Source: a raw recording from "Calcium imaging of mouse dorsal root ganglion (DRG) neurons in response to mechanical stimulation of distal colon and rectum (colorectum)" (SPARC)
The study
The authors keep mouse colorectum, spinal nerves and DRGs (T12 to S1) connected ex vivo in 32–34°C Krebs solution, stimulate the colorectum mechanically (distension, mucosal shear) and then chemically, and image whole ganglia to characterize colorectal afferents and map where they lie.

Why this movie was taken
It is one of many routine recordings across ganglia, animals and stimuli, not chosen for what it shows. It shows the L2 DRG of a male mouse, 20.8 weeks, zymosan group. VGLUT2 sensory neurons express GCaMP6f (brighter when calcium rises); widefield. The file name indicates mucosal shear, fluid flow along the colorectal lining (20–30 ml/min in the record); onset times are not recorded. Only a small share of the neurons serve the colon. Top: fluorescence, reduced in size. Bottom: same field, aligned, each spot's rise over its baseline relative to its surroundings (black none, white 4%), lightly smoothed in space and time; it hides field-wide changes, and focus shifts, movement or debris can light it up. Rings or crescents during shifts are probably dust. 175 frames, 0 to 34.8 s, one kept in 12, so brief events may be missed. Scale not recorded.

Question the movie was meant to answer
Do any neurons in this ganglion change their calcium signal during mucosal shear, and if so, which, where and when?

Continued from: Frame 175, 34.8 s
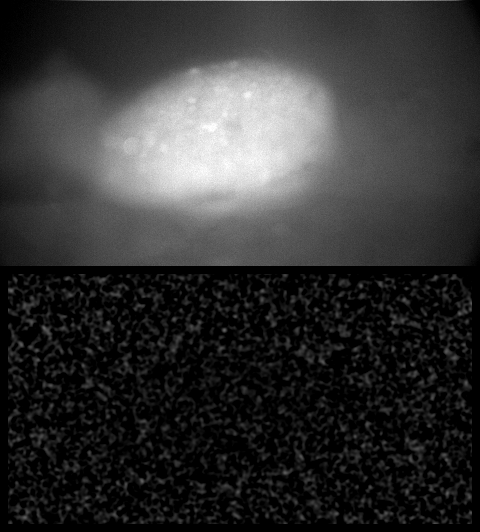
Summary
The L2 ganglion houses the somata of sensory neurons, of which very few should serve the colorectum; reviews and tracing place colorectal afferents mainly at T10 to L1 and L5 to S1 (PMC6288476, PMC12401814). Shear that opens mechanically gated channels in their endings should send spikes to the soma, where calcium entry brightens GCaMP6f. Most visible neurons stayed quiet, including the compact bright somata, whose brightness probably reflects indicator level or resting calcium.

A neuron near the pale disc rose from 7.8 s, peaked at 8.6 s (local fluorescence about 2.5% above baseline) and again at 9.8 s, held a low plateau and returned to baseline by 11.8 s, as at least two bursts would give. A neuron beside the dark mark at the opposite end was active repeatedly: 3.0 to 6.4 s, 11.6 to 17 s and from 29.2 s to the end. A small soma deeper inside gave brief pulses at 20.0 and 25.2 s. Two fainter sites, one active at 24.0 to 25.8 s and one beside the first neuron at 28.6 to 29.6 and 32.8 to 34.6 s, remain uncertain.

The ganglion stepped sideways by about 1% of the disc's width near 4.8 s and roughly back near 26.5 s. Three other shear recordings step at nearly the same times, so these probably mark flow starting and stopping.

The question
Yes, a few neurons changed their calcium signal; none can be assigned to shear. The neuron near the disc (clearest at 8.6 and 9.8 s) fired within the inferred flow period, but about 3 s after its start and in one episode. The neuron beside the dark mark (clearest at 5.0, 14.2 and 31.4 s) began before that period and was strongest after it; it also brightens in two other recordings focused at another depth, one with distension. The small soma (20.2 and 25.4 s) pulses in shear and distension recordings alike. Spontaneous activity explains the last two best. The frames at 1.8, 18.8 and 28.2 s show the ganglion quiet. All rises are small: a related study with this method required 3% within 0.2 s (PMC6513768). Deep somata, sparse spikes and brief events could have been missed.

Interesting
1. The neuron beside the dark mark may be an ongoing, spontaneously active cell. Spontaneous transients occur in sensory neurons in an inflammatory pain model and stop when lidocaine blocks the nerve (PMC11017743). I am fairly confident it is a neuron, less so that its firing is spontaneous. Blocking its nerve during no-flow recording would tell whether spikes arise in the periphery or in the ganglion.

2. The neuron near the disc fired in one bout of about 4 s, possibly within flow. Its ending may respond and adapt, or the timing may be chance; faint rises at its position in other recordings of this ganglion favour chance. Repeated, time-stamped flow with no-flow controls would decide, and tracer injected in the colon would show whether it is a colorectal afferent at all.

3. The paired steps near 4.8 and 26.5 s suggest that flow itself pulls slightly on the ganglion through its nerves. Contraction is a less likely source if, as in the related preparation, the bath held nifedipine (PMC6513768). Could such traction excite axons or somata directly? Moving the nerve gently without flow would test it.

